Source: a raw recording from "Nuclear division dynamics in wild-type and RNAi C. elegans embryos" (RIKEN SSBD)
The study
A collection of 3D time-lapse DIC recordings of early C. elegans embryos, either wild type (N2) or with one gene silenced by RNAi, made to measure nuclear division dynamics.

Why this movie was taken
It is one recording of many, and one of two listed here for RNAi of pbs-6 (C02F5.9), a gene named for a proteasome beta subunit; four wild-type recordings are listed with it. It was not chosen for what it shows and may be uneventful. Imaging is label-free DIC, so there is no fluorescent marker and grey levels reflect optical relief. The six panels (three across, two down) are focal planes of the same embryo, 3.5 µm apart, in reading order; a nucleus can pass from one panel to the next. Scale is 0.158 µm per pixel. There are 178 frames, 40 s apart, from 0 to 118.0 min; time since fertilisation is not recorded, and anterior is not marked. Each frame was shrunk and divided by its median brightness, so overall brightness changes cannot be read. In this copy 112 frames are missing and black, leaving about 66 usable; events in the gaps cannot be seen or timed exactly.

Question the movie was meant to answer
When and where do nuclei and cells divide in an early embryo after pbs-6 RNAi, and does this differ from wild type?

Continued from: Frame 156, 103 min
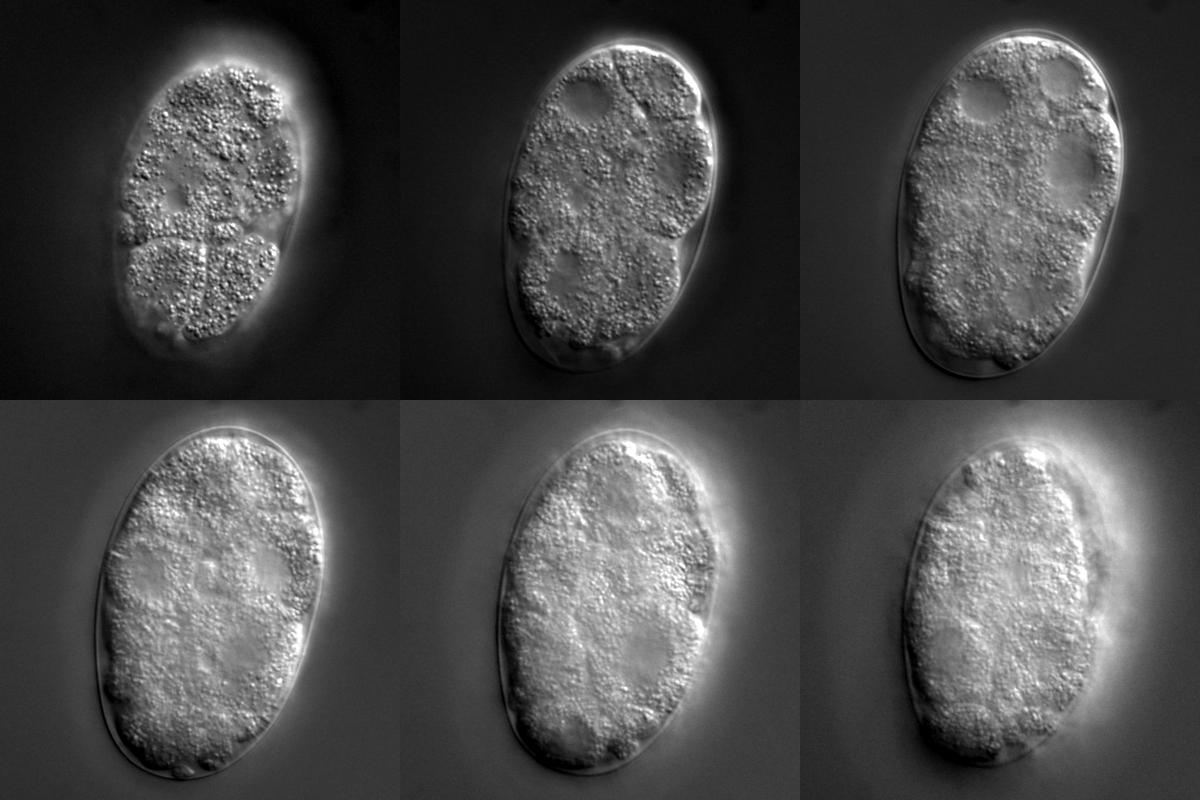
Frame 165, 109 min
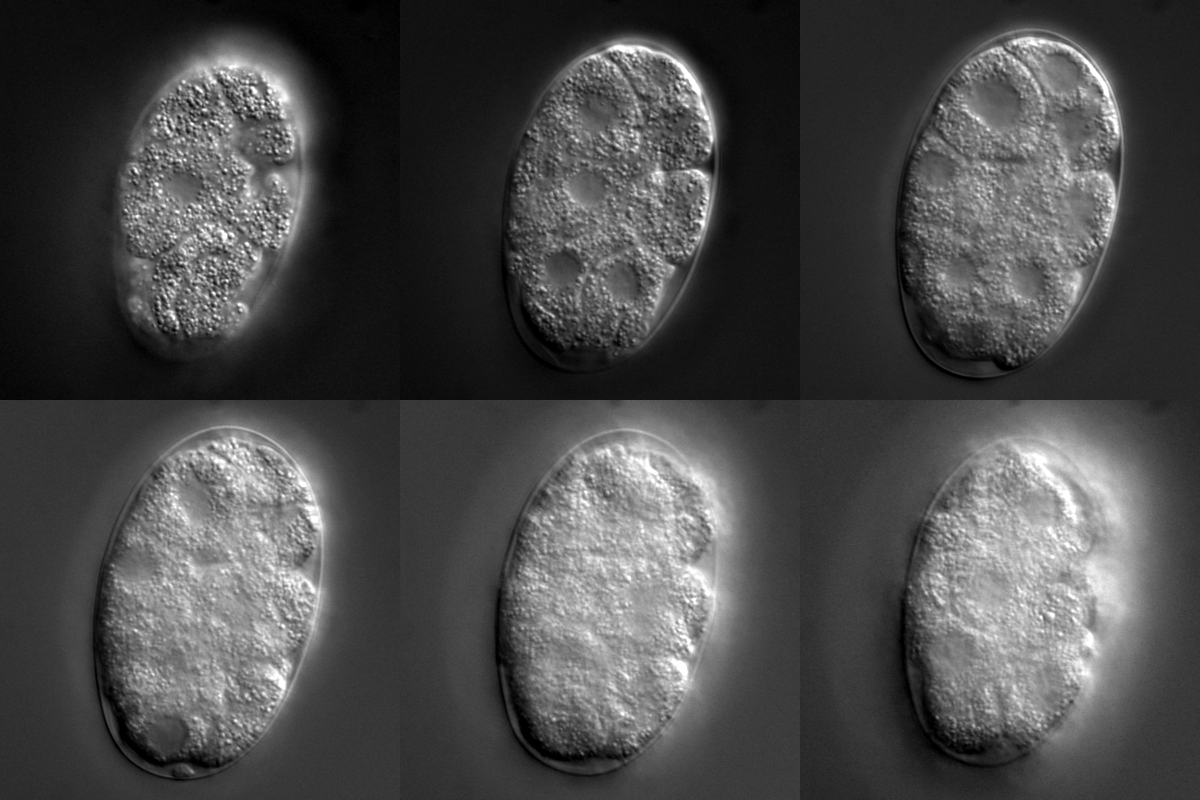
E cleaves while the AB daughters return to interphase, with MS probably dividing at about the same time as E. E's broad yolk-poor area is replaced by smaller clear zones on either side of a flank notch that appears by 108 min and becomes a deep transverse cleft by 109 min, as expected for Ea and Ep. MS's clear area loses its shape between 104 and 107 min, and a gap opens along its flank by 108 min, but its partition is unclear.

The AB daughters now have sharply bounded nuclei, including two side by side in the shallow anterior cells, and the mid-embryo contact has lost its straight edge as cortical tension probably falls. C becomes rounder behind a clear curved boundary, perhaps preparing for mitosis, but C and P3 nuclei remain intact.

E took about 32 min between cleavages but only 5–10 min from envelope breakdown to cleavage. Slow interphase again accounts for most of the delay; its link to pbs-6 remains unproven.

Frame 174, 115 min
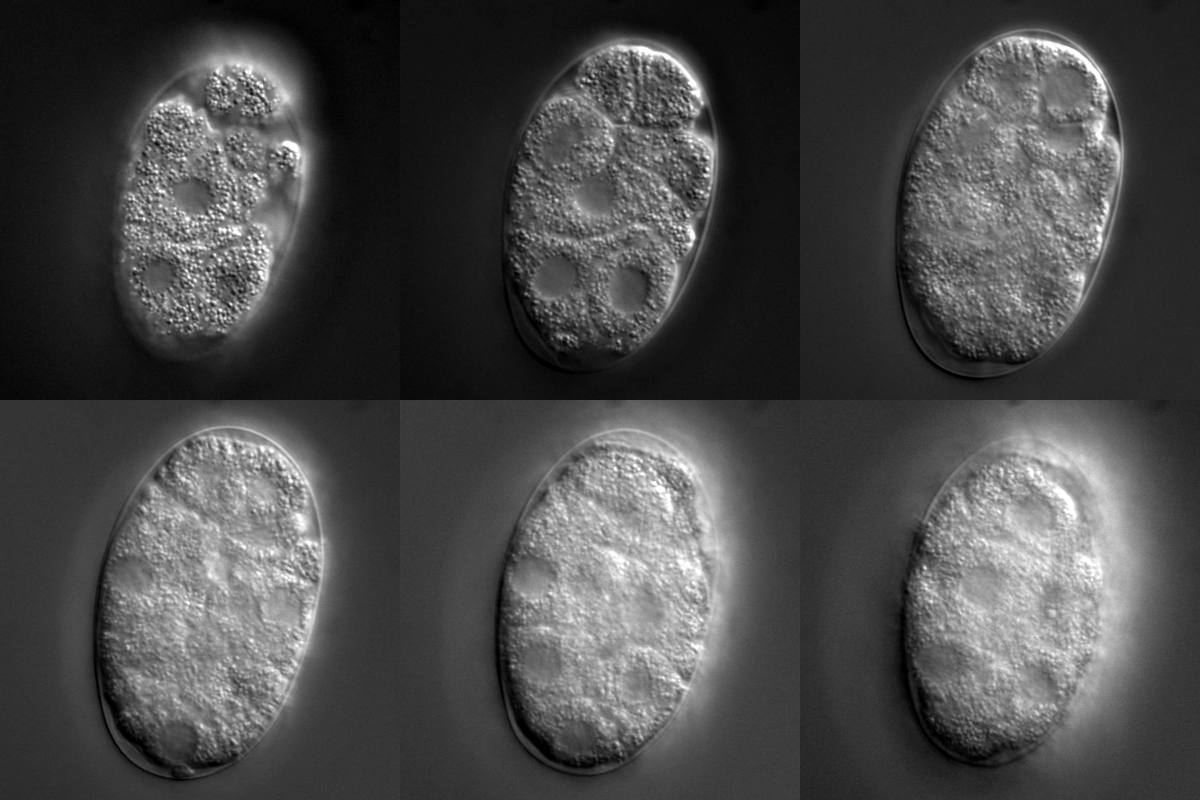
C divides while the AB daughters stay in interphase and P3, its germline sister, keeps an intact nucleus. At 109 min C still had a large bounded nucleus. By 113 min this has become a long, soft-edged clear zone lying obliquely in C and spanning depth, so its envelope probably broke down between 109 and 113 min and the spindle is already elongating. A furrow then cuts in from C's free flank between 113 and 114 min, and by 115 min a boundary separates two rounded daughters, each with its own vague clear area. One lies at the posterior tip beside P3 (probable Cp); the other is more anterior and bulges toward the shallow surface (probable Ca), with gaps opening at the shell as expected under high mitotic cortical tension.

P3's nucleus stays sharp throughout, preserving the germline lineage's later clock. C took about 35 min between cleavages but no more than about 6 min from its last intact nucleus to a complete partition, the same pattern of slow cycling with prompt mitotic exit.

At the anterior end, two shallow AB descendants keep large, sharp nuclei and clearer partitions, and a third bounded nucleus lies deeper at the anterior tip. The cleft left by E's division shifts posteriorly and narrows at mid-depth, as expected after furrow relaxation. Rounded nuclei appear in the deep planes, probably including E or MS daughters rebuilding envelopes.

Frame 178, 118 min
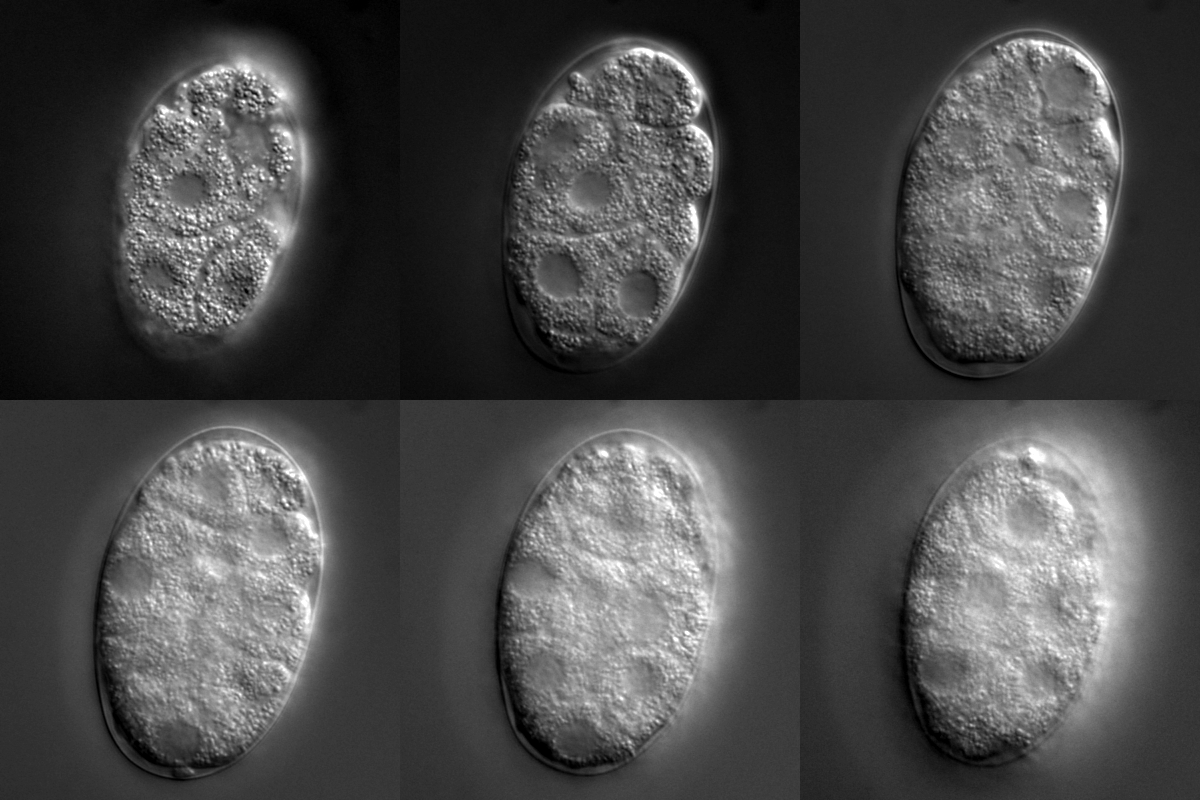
The embryo ends the recording with C's daughters leaving mitosis and the other visible cells in interphase. The clear areas in probable Ca and Cp stay vague at first; by 118 min Cp's has become a more distinct rounded zone deeper in the cell, so its envelope is probably re-forming, while Ca's is still soft-edged. A small bleb appears at the surface between the two sisters, probably left-over cortical activity after cleavage.

P3 keeps a large, sharply bounded nucleus to the last frame, about 39 min after its birth at P2's division, so the germline precursor is the slowest cell whose nucleus can be followed. No new envelope breakdown or furrow is evident.

Posterior cells spread in the shallowest plane and one flank cell brings a yolk-poor nuclear area into view, probably as falling cortical tension and adhesion compact the group. Another bounded nucleus becomes clear along the same flank, and a deep posterior nucleus sharpens, consistent with nuclear growth or movement. At the anterior end, two shallow AB descendants keep large, sharp nuclei with a distinct partition between them, and a third nucleus persists at the tip.

Overall, the lineages divide in normal order, but each cycle whose start and end can both be seen is long. Depletion of pbs-6 could contribute; an unrecorded temperature difference could too.

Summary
The embryo alternates nuclear growth with mitosis. CDK1 is known to dismantle nuclear envelopes, spindles and polarity place the furrows, and proteasomes destroy cyclin B and securin to permit exit. The zygote's pronuclei met by 3 min, and it cleaved asymmetrically into AB and P1 by 13–15 min. AB divided at 39–43 min and P1 at 43–45 min. ABa and ABp divided in depth around 71–74 min, EMS by 77 min and P2 by 79 min. Eight interphase nuclei were visible at 91 min. AB granddaughters divided around 99–103 min, E by 109 min, MS probably at about the same time, and C at 113–115 min. P3 was still undivided, with an intact nucleus, at 118 min.

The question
Largely yes for the early divisions. The movie times them to within a few minutes and places them by lineage: 13–15, 39–45, 71–79, 99–109 and 113–115 min. AB led P1, AB's daughters led EMS and P2, E led C, and C led P3; axes and asymmetries looked normal. The pace differed from wild type. Cleavage to cleavage, AB took about 24–30 min, P1 about 30, AB's daughters about 28, EMS about 31, E about 32 and C about 35. In three wild-type recordings of the same collection AB took about 12–14 min, P1 about 13–15 and AB's daughters about 14, so this embryo ran at roughly half speed. The second pbs-6 RNAi recording was also slow, but less so (AB about 19 min). Mitoses took about 10 min or less and none arrested; wild-type zygote and AB mitoses took roughly 4–5 min, and the gaps here are too wide to exclude some mitotic lengthening. Temperature and depletion level are unknown, so the slowing cannot be assigned to pbs-6. Later counts are incomplete.

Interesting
1. AB, P1, AB's daughters and EMS all slowed by a similar factor of about two while cell order held. Mild proteasome loss or slow replication could do this, but so could a cool slide: early cycles scale with a Q10 near 2.8 (PMC12394406), so about 7 °C would be enough. I am confident of the slow cycles, not of the cause. Temperature-matched controls, a proteasome-activity reporter, and histone and PCNA markers would separate these.

2. ABa pinched at its anterior end from 48 min and relaxed by 55 min with its nucleus intact; ABal lost a similar notch by 91 min. These are probably transient actomyosin contractions rather than failed divisions, with moderate confidence. Myosin and membrane markers, compared with wild type, would test this.

3. C divided by 115 min, about 35 min after its birth, while its sister P3 kept a sharp nucleus to the end, at least 39 min. The delay between somatic and germline sisters, known in wild type from P1's lag of about 2 min behind AB (PMC7859328), therefore persists here and may be stretched along with the whole clock. Longer imaging with histone and P-granule markers, alongside controls, would show whether the C–P3 lag scales with cycle length.

